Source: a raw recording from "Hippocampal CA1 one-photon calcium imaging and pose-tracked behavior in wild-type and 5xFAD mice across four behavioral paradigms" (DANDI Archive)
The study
A collection for asking how CA1 cells represent place, movement, objects and context across days, genotypes (wild type, 5xFAD) and treatments (saline, MK-801).

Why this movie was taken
One of many recordings, not chosen for its content. Wild-type male mouse F32, 12 months old, moves freely in a fear-memory test, in the chamber where it was shocked, then given saline, 7 days earlier; it first explored the chamber a week before that. No shock or injection today. Dorsal CA1 is imaged through a GRIN lens with a one-photon miniscope; GCaMP6s brightens as calcium rises in active neurons. Left: fluorescence, fixed contrast. Right: dF/F above each pixel's 30th percentile in this clip, diffuse background changes subtracted, black 0 to white +91.2%; field-wide changes show only on the left. Pixels 2.5 µm. 178 frames, about 0.34 s apart, each averaging 10 raw frames, so fast events are blurred; rigid motion correction; bleaching uncorrected. 0-59.43 s, starting 75 s into the session. The animal is not shown. Scored from behaviour video: repeated freezing bouts from 0.0 to 41.7 s, then 50.6-51.8 and 52.9-57.8 s; body motion index highest at 44-50 s.

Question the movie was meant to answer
Which parts of the CA1 field change in calcium signal, when, and does this relate to freezing or movement?

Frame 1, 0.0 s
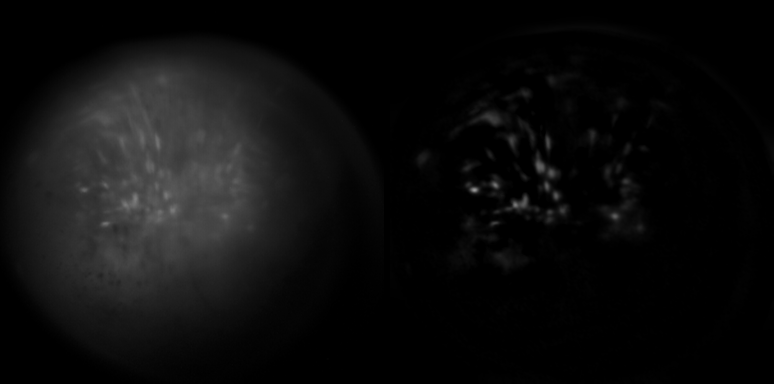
Dorsal CA1 is seen here through the GRIN lens as a sparse population of active cells, probably mostly pyramidal neurons, whose GCaMP6s reports calcium entry. The sensor is driven by the broadly active CAG promoter, which elsewhere in the brain labels mostly neurons but also some presumptive astrocytes (PMC8426581), so cell type is inferred here. From other work, pyramidal cells combine entorhinal and CA3 input, local interneurons limit how many fire together, and different subsets represent places, contexts and movement states. Bursts open voltage-gated calcium channels, and GCaMP6s turns the resulting rise into a glow that outlasts the spikes by a second or more. The test asks which cells become active in a chamber paired with shock a week ago, and whether their activity follows freezing or movement.

At this moment the mouse is scored as freezing, yet CA1 is not silent: several dozen compact spots, probably somata, stand above their own low baselines in two clusters with a quieter gap between them. Most are only modestly raised, with a few stronger ones at the edge of the larger cluster. Softer patches around them are probably out-of-focus cells and neuropil. The streaks fanning outward could be proximal dendrites or somata stretched by off-axis lens aberration. Because bleaching is uncorrected, some of this early elevation may not be firing, and one frame cannot tie it to freezing.

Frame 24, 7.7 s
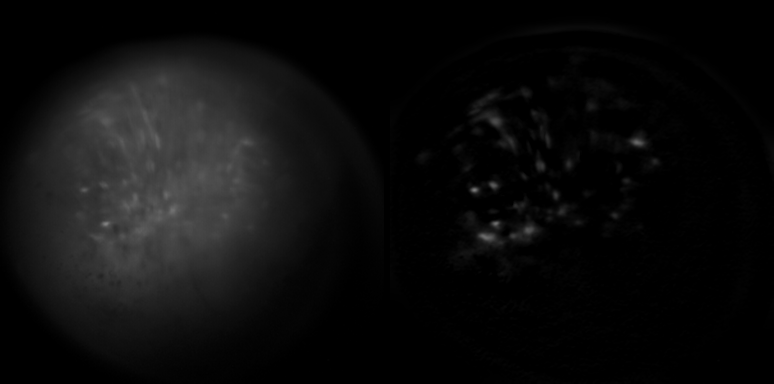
CA1 activity passes from one small group of cells to another while the mouse is in its period of repeated freezing bouts. The central cells that were raised at the start sink over several seconds, as does the strongest spot low in the smaller cluster. Meanwhile other cells switch on one by one: one at the lower margin of the larger cluster flares by 4.0 s and has largely faded by 7.7 s, another near its lower outer edge rises by 5.0 s and stays up, joined by a neighbour, and one at the far side of the smaller cluster appears at 6.4 s and brightens.

Each rise probably reports a burst, and each fall calcium being pumped out and GCaMP6s slowly releasing it. Bleaching could add to the fading but not produce these local rises. The staggered timing argues against one shared field-wide drive. Inhibition may keep the groups small; replay-like bursts during immobility are possible but unresolved at this frame rate.

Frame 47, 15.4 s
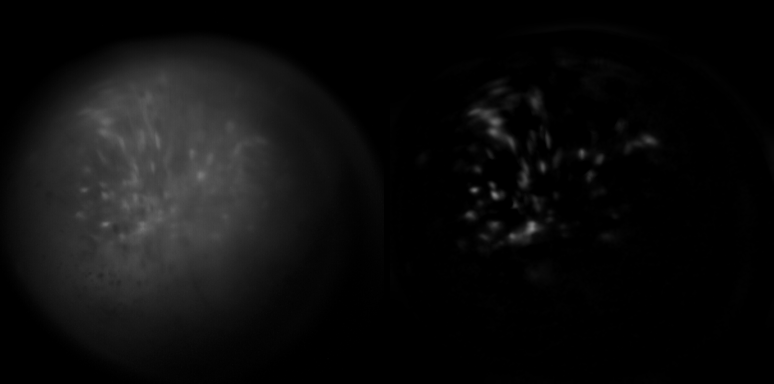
CA1 activity shifts toward the larger cluster and becomes less sparse there, starting while the mouse pauses between freezing bouts (7.6-9.7 s) and moves. Within that pause a cell beside the persistently active outer pair switches on, firing strongly by 10.4 s and decaying slowly, and cells in the formerly quiet gap begin to rise from about 9 s, one fading within a few seconds while others stay up. The diffuse raw glow across the whole field also climbs by about 6-7%, then sinks again by 14 s. Once freezing resumes, one elongated spot along the inner side of the larger cluster peaks near 11.4 s and its neighbour takes over by about 13 s, then cells at the upper edge strengthen through 15.4 s. Meanwhile the strong cell on the far side of the smaller cluster dims until about 14 s, then partly recovers.

Staggered onsets with multi-second plateaus suggest repeated bursting in overlapping groups, with GCaMP6s decay prolonging the overlap. Shared input or eased inhibition could recruit neighbours, but overlapping out-of-focus light could exaggerate their grouping. About as many cells switch on in two seconds of later freezing as during the pause, so turnover argues against a single fixed "freezing" ensemble. The brief field-wide brightening is a better candidate for a movement signal, in neuropil, glia or blood flow.

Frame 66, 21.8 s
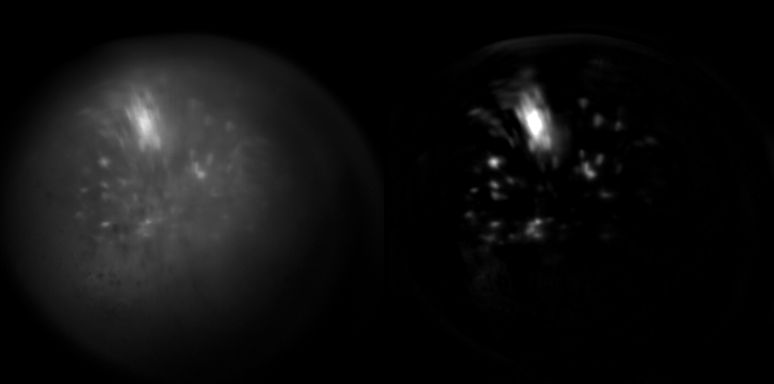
A whole patch of CA1 at the upper edge of the larger cluster now becomes intensely active, unlike the single-cell turnover seen before. The outer part of this edge brightens to about 16.8 s and then fades. A second stretch, roughly 100 µm toward the gap, starts to rise near 18.3 s and climbs for three seconds, passing the +91% display limit from about 20.5 s and plain in the raw fluorescence. Elsewhere changes stay cell-sized: a gap cell brightens from 17.5 s and peaks near 19.5 s, its close neighbour joins by 19.8 s, and one on the outer side of the larger cluster rises from 19.1 s and peaks near 21.5 s.

The streaks within the patch suggest several cells plus neuropil, though one bright out-of-focus cell could contribute. The slow climb suggests a local calcium wave. The two stretches are hardly bridged by active tissue, so a direct handover is uncertain. Such microwaves are reported in hippocampus after viral expression of calcium indicators (PMC11265795), so this may not encode memory; clustered bursting remains possible. The patch ignites during a two-second pause between freezing bouts (17.1-19.3 s), while the mouse moves, then keeps climbing after freezing resumes, so one event cannot link it to either state.

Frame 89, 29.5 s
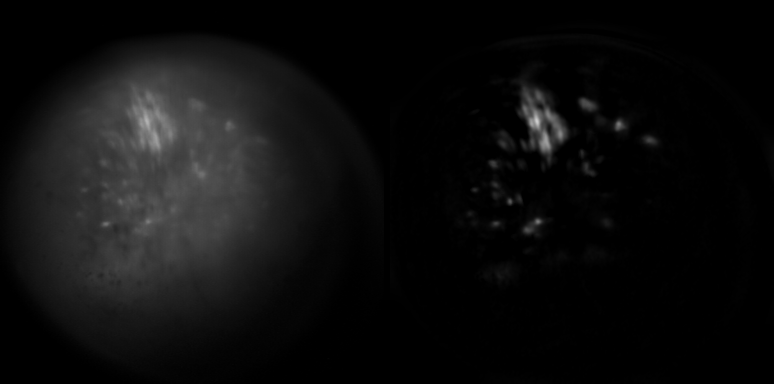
The calcium event in the upper patch of CA1 peaks, spreads a few tens of micrometres toward the gap in under three seconds, then subsides. Tissue nearest the earlier hot spot saturates the display by 23.2 s and the gap-side flank by 24.5 s. From 25.5 s the glow separates into several elongated elements that dim together but are still raised at 29.5 s. That weakens my single out-of-focus cell explanation and favours several neighbouring cells plus neuropil. The spread and slow decay fit a local calcium wave, though clustered bursting with GCaMP6s decay remains possible and scattered light may exaggerate the spread. The peak and most of the decline fall within one unbroken freezing bout (22.3-27.8 s), so the event does not simply mirror freezing.

Most other cells do not join the peak, and the bright cell on the outer side of the larger cluster fades. Between about 27.5 and 28.9 s, roughly ten spots in both clusters rise almost together, most clearly three along the upper, far edge of the smaller cluster. In the second before, hardly any had risen. The mouse is pausing briefly between freezing bouts (27.8-28.4 s), so movement-related shared input is possible, but a small focus shift with the movement could mimic it.

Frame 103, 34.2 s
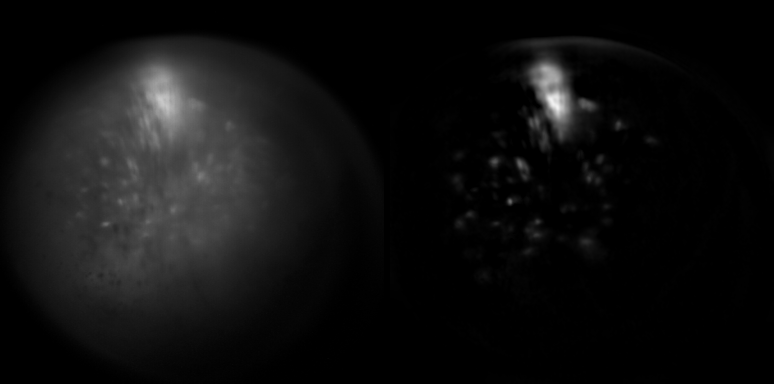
A second local calcium event starts in upper CA1 before the first has cleared, in tissue just outward and on the gap side of the old patch. A faint glow at its outer margin by 31.2 s strengthens slowly to 32.6 s, then climbs steeply and extends inward, its brightest part near the display limit at 34.2 s. The earlier elongated elements keep fading, so neighbouring tissue is recruited rather than the old patch reignited. This strengthens the calcium-wave reading, although repeated clustered bursting could look similar. Its smoother texture suggests neuropil or cells outside the focal plane.

Separately, scattered cells in both clusters rise between 30.2 and 31.2 s, more nearly together than before. That could be shared input or a brief network burst, but a small focus shift could mimic it. Of the three far-edge cells, the one nearest the patch strengthens until about 32 s while the outer two weaken, so they look like separate bursts rather than a wave.

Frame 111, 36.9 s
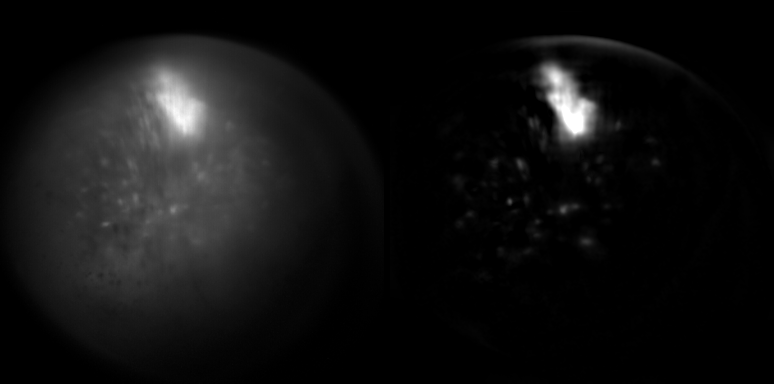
The second calcium event now travels through upper CA1, inward and toward the smaller cluster. Its brightest zone advances roughly 60 µm in 2.7 s, about 20-25 µm/s, and goes well beyond the display limit by 36.6-36.9 s, while the outer end where it began brightens until about 35.6 s and then dims. Such a slow, sustained front suggests recruitment from neighbour to neighbour, and the speed is close to that reported for GCaMP-linked hippocampal microwaves, so I now favour a wave over clustered bursting. Fine streaks within the glow argue that cells or processes take part, not only neuropil. The far-edge cell nearest the patch is engulfed by 36.9 s, though scattered light could contribute.

Ordinary turnover continues elsewhere: one gap cell rises by 35.3 s, its neighbour overtakes it by 36.6 s, and many of the scattered cells that rose together now decline. The wave advances within the period of repeated freezing bouts, but its smooth progress shows no clear link to them.

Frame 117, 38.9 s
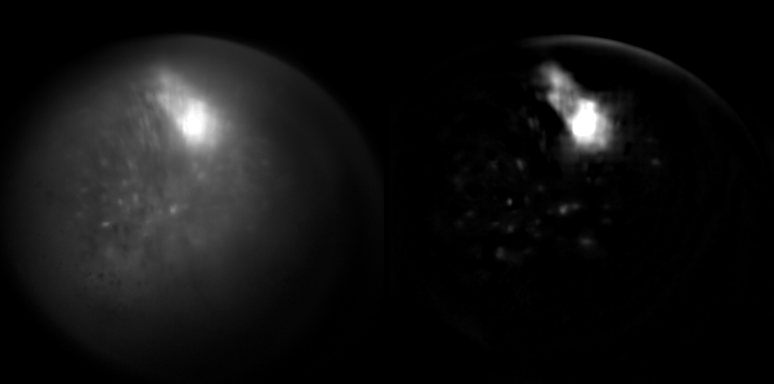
The second calcium wave keeps travelling through upper CA1, and its saturated core shifts mostly sideways, toward the smaller cluster, while newly recruited tissue extends about equally inward. The core moves roughly 25-40 µm in 2 s, so the wave keeps close to its earlier pace. A softer fringe appears on its leading flank by 38.6 s and strengthens by 38.9 s. Behind it, the outer tissue where the wave began dims into separate streaks, and the inner edge that was brightest at 36.9 s starts to fall. Calcium is therefore rising in new tissue while clearing from old, which favours a moving band of recruitment over one site brightening and scattering more light. Activity-dependent excitation of neighbours could carry it, but the coupling is not visible here.

The gap pair remains active but weakens, and several cells along the near edge of the smaller cluster fade, although background subtraction beside so bright a patch may exaggerate this. A few cells at the lower edge of the larger cluster brighten modestly, so sparse turnover continues away from the wave.

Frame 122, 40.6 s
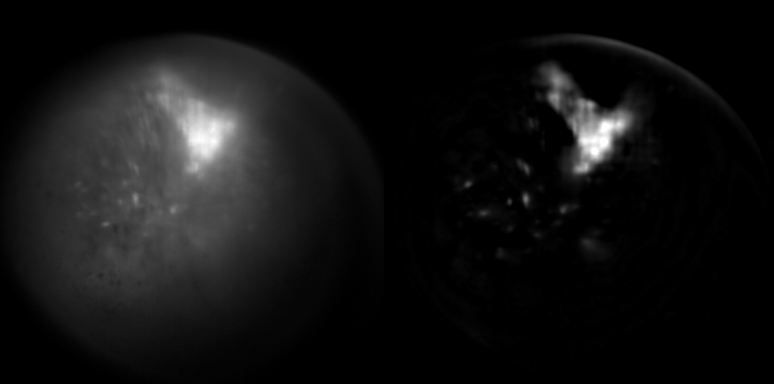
The second calcium wave changes from a compact core into a band roughly 200 µm long crossing upper CA1. Its saturated centre falls first, mostly below the display limit by 39.6-40.0 s, and breaks into fine streaks, probably individual cells or processes clearing calcium at different rates. From 40.0 s fresh tissue rises at both ends, inward toward the gap and sideways toward the smaller cluster, and by 40.6 s this rim outshines the tissue behind it. A new bright rim ahead of a fading interior strengthens the case for recruitment over scattered light. The middle of the front advances as well, by roughly 30-40 µm in 1.7 s, so the whole front keeps moving at near its earlier pace while it widens.

Apart from the wave, several cells on both the inner and outer sides of the larger cluster rise nearly together from 40.0-40.3 s, while the gap pair keeps weakening. Shared input is possible. The rises begin at the start of a freezing bout (39.9-41.7 s), just after a short pause, but one coincidence cannot link them to either, and a small focus shift could mimic them.

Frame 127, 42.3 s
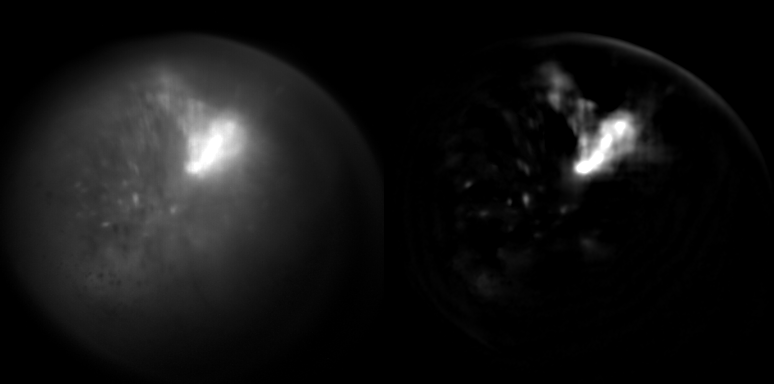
The second calcium wave gathers into a continuous bar of intense activity across upper CA1 and keeps advancing, perhaps a little more slowly. Its rim climbs past the display limit along roughly 150 µm of a 200 µm bar by 41.3 s, joining the middle to both ends. From 42.0 s this core thins in place, while its gap-side tip stays brightest and the leading edge creeps on, about 20-30 µm over the interval, as a softer fringe toward the smaller cluster. The older limb behind keeps dimming into streaks as its cells or processes probably clear calcium. Tissue along the front thus peaks together, then recruits new neighbours. Scattered light could account for part of the fringe.

The raw glow also rises across the whole field, including far from the wave, by about 15% between 39.6 and 42.6 s. That corner stayed flat while the wave was already intense at 34-38 s, so scattered light alone does not explain it; diffuse neuropil, glial or blood-flow changes are possible. The scored freezing-bout period ends at 41.7 s with no abrupt change in the wave, which weakens any tight link to freezing. In the larger cluster, the cells that rose together mostly dim, while faint diffuse signal appears at its lower margin from 41.3 s, possibly neuropil or out-of-focus cells.

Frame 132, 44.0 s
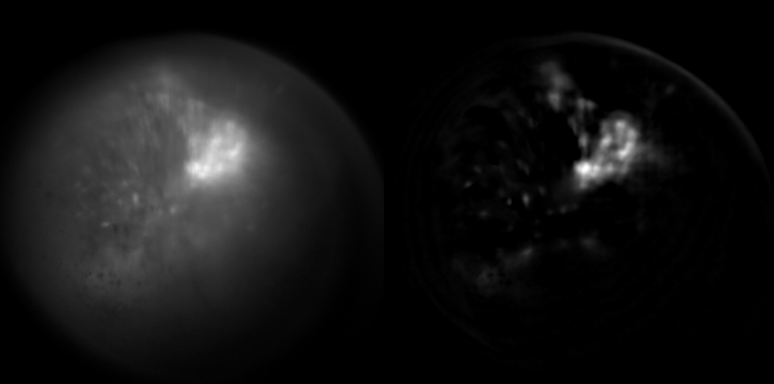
The second calcium wave loses intensity but keeps recruiting tissue at its usual pace, now reaching the near side of the smaller cluster. Its bar drops below the display limit along most of its length by 43.0 s and breaks into spots. The earlier soft fringe becomes a curved rim roughly 40-50 µm ahead by 43.6-44.0 s, leaving a dimmer interior. Scattered light alone should fade with the bar, so part of that fringe was probably early recruitment. The beaded texture suggests several cells peaking and clearing calcium separately. The gap-side tip stays brightest but also weakens, and its inward extension from 43.3 s is slight. Peak calcium thus falls while the front still moves about 20 µm/s, so amplitude and progress are not tightly coupled.

Separately, the diffuse signal at the larger cluster's lower margin sharpens into a faint, broken arc reaching below the gap from 43.3 s. It lies several hundred micrometres from the wave and may be an independent local event, or part of the raw brightening that is still climbing across the whole field. The wave was already weakening before 44.0 s, when the highest-motion period begins, so that movement peak did not trigger its decline.

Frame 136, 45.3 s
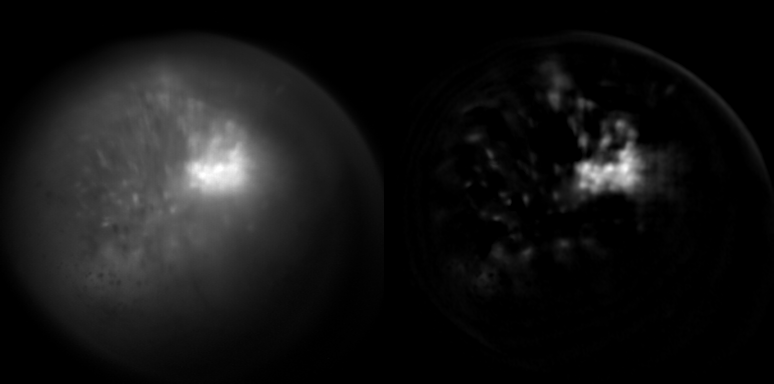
The second calcium wave brightens again as it crosses into the smaller cluster, pushing inward toward the centre of the imaged CA1 field. The curved outer rim keeps fading into separate spots as its cells or processes clear calcium. Meanwhile tissue between the gap-side tip and the smaller-cluster flank fills in from 44.7 s, and the flank climbs fastest, reaching about the display limit by 45.3 s. There the front advances roughly 30 µm in 1.3 s, close to its pace during the dim phase, so what changes is mainly brightness. Tissue here may hold more cells, more indicator or cells nearer focus, or may fire harder. The growing haze beyond the flank could be scattered light.

From 44.7 s, several cells across the larger cluster also brighten, most clearly along its outer and upper parts by 45.3 s, and the raw glow continues to rise across the whole field. The highest-motion period has just begun, so movement-related input is plausible for both, although the field-wide rise began about four seconds earlier and a small focus shift could mimic the cell-sized rises. The wave's brightening also coincides, though its path was already established before the movement.

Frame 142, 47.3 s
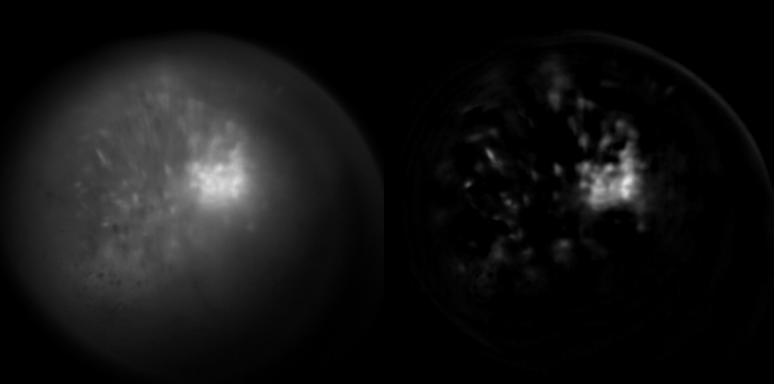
The second calcium wave keeps moving inward through the smaller cluster but loses intensity. Its core is strongest around 45.7-46.0 s, then falls mostly below the display limit by 47.3 s and separates into spots and fine streaks. Its inner edge still advances roughly 35-40 µm in 2 s, close to its early speed, while the gap-side tip clears and the smaller-cluster flank stays brightest. Tissue ahead is thus still being recruited, but probably with smaller calcium rises. The haze beyond that flank fades with the core without resolving into cells, which supports scattered light there. Dark tissue ahead of the front may be partly a background-subtraction effect.

Meanwhile, an elongated cell and a few others in the outer larger cluster strengthen by 46.0 s and remain raised, a gap cell joins from 46.3 s, and several lower cells fade. These staggered, opposite changes make a focus shift less likely. The raw glow of the whole field reaches its highest level near 46 s, about 30% above baseline even far from the wave. The mouse is in its highest-motion period, so movement-related input is plausible for that glow, but cell-sized turnover looked similar during freezing.

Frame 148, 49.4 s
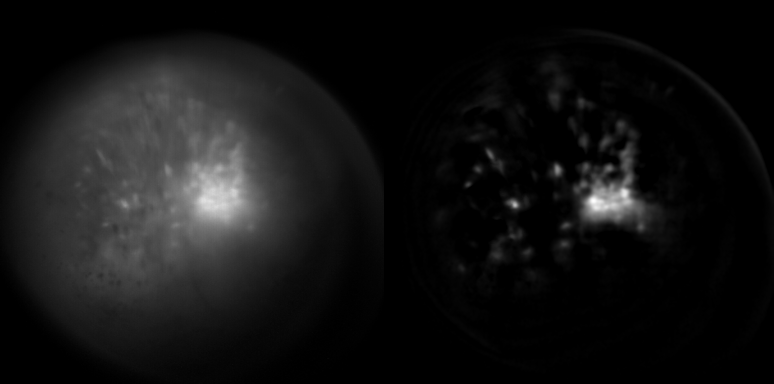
The second calcium wave partly recovers its brightness as it travels inward through the smaller cluster, near the centre of the imaged field. Its inner rim refills from 48.0 s, while the tissue behind dims into beads, probably cells or processes clearing calcium separately. The brightest band and the leading edge both shift inward by about 35-40 µm in 2 s, so the wave holds the steady pace it has kept through its dim and bright phases. Tissue just inside the edge climbs toward the display limit, and peak activity passes from the smaller-cluster flank to the gap side by 49.4 s. Brightness has waxed and waned several times while the front simply advanced, which fits neighbour-to-neighbour recruitment through tissue that responds, or is seen, unequally. The haze beyond the flank returns with the core, consistent with scattered light, though early recruitment is possible.

In the larger cluster, an inner cell brightens from 48.0 s and a gap cell from 47.7 s, while the elongated outer cell fades. Movement remains high throughout, yet neighbouring cells diverge, so it does not drive them uniformly.

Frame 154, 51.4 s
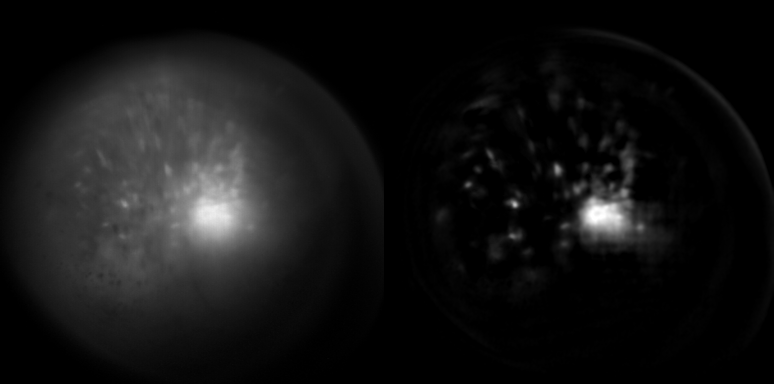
The second calcium wave brightens again to about 50 s, then holds a plateau while it keeps advancing past the centre of the imaged field, along the gap side of the smaller cluster's lower end. The broad bar seen at 49.4 s contracts from its smaller-cluster end into a compact core on the gap side. The core passes the display limit near 50.0-50.4 s, dips briefly around 51.0 s and passes it again by 51.4 s, while its raw fluorescence stays almost level. The front gains roughly 40 µm in 2 s, and the spots behind it fade as cells or processes probably clear calcium. The core also loses its beaded texture and its raw glow widens, so recruitment may now include deeper cells or neuropil. The haze toward the smaller cluster and ahead of the core is mostly scattered light or, given its blocky outline, a processing effect, so it is weak evidence of recruitment.

Movement gives way to scored freezing at 50.6 s. The wave shows no abrupt change there, since its climb had already levelled off and its front keeps moving, which further separates it from behaviour. In the larger cluster, the bright inner cell and the gap cell stay active, an outer cell brightens by 51.4 s, and the elongated outer cell fades, so sparse turnover also continues.

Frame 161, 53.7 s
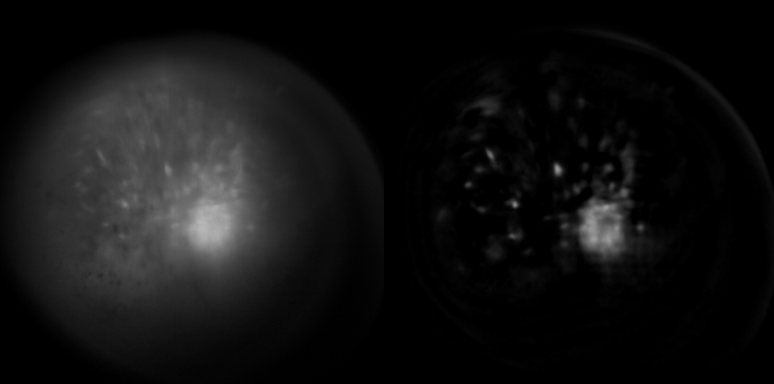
The second calcium wave passes its peak and spreads further as it weakens, moving beyond the centre of the imaged field. The compact core stays beyond the display limit through 51.7 s, then drops below it by about 52.4 s, and the raw glow dims too, so a real loss of signal accompanies the spread. The active patch meanwhile shifts roughly 40 µm onward in 2.3 s, and its older edge retreats into faint spots as its new edge extends. By 53.1-53.7 s a brighter, uneven rim surrounds a slightly dimmer interior. Cells there are probably clearing calcium while neighbours rise, although background subtraction may deepen the hollow and square the outline. The side haze fades with the core, favouring scatter or processing.

The raw glow across the whole field also declines from about 51 s. The wave's decline spans the pause between freezing bouts and continues after freezing resumes at 52.9 s, again without a clear behavioural link. The bright inner cell and gap cell remain active, while the elongated outer cell rekindles at 53.7 s, so sparse firing probably continues.

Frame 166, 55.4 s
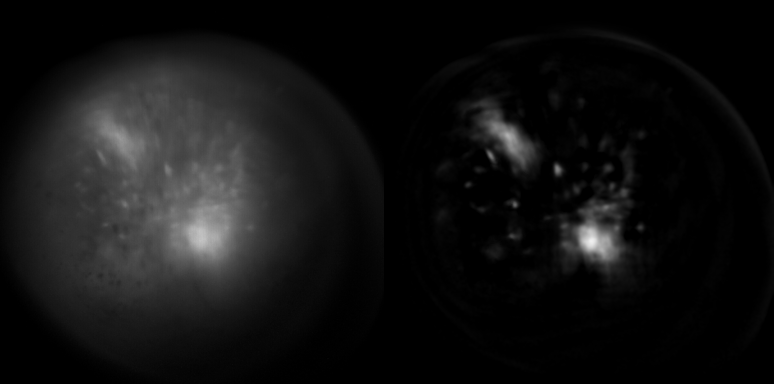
A separate local calcium event ignites in the outer, upper part of the larger cluster while the second wave brightens once more and then halts. A faint glow at the cluster's outer end lengthens into a band by 54.4 s, then climbs steeply through 55.4 s, with its strongest part shifting toward the gap. Raw fluorescence rises too. Tissue spanning roughly 150-200 µm brightens within about a second, faster than the earlier front crept, so cells and processes there may be recruited almost together. Much of the upper-edge tissue that glowed near 17 s lies inside this patch, so it can be active again about 38 s later. The intervening tissue stays dark, arguing against direct spread from the other wave; shared excitability or input is possible. Its smooth texture suggests neuropil or out-of-focus cells.

Meanwhile the second wave's hollow fills on its gap side, nearing the display limit from 54.7 s and shifting its peak roughly 30 µm, while older tissue breaks into fine streaks. Its leading edge stops advancing at about 54.7 s, below the smaller cluster, after a steady progress near 20 µm/s. The elongated outer cell dims beside the new band, perhaps partly through background subtraction. Freezing is scored throughout, but the older wave also brightened during movement.

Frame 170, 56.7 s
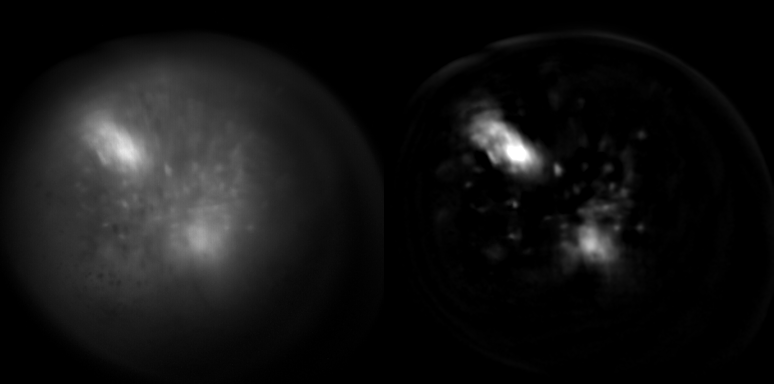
The new event in the outer, upper part of the larger CA1 cluster becomes the stronger of the two, while the second wave subsides. Its peak jumps roughly 40 µm toward the cluster's inner end by 56.1 s, passes the display limit there, and then holds its place to 56.7 s. Raw fluorescence climbs too, so calcium is probably still entering. Tissue toward the cluster's outer end and along its outer flank also fills in and resolves into streaks and spots, which suggests several cells or processes and weakens my neuropil or out-of-focus reading at 55.4 s. After near-synchronous ignition, activity thus widens to both sides of a stationary peak, rather than crawling in one direction as the second wave did; local spread is plausible but brief.

The second wave dims without visibly advancing, probably calcium clearance outpacing recruitment; given its earlier lulls, this may not be its end. That one event grows while the other fades argues against a field-wide drive, and both changes unfold within scored freezing. Sparse cells persist, including the bright cell between the events, though it dims modestly, perhaps partly through background subtraction.

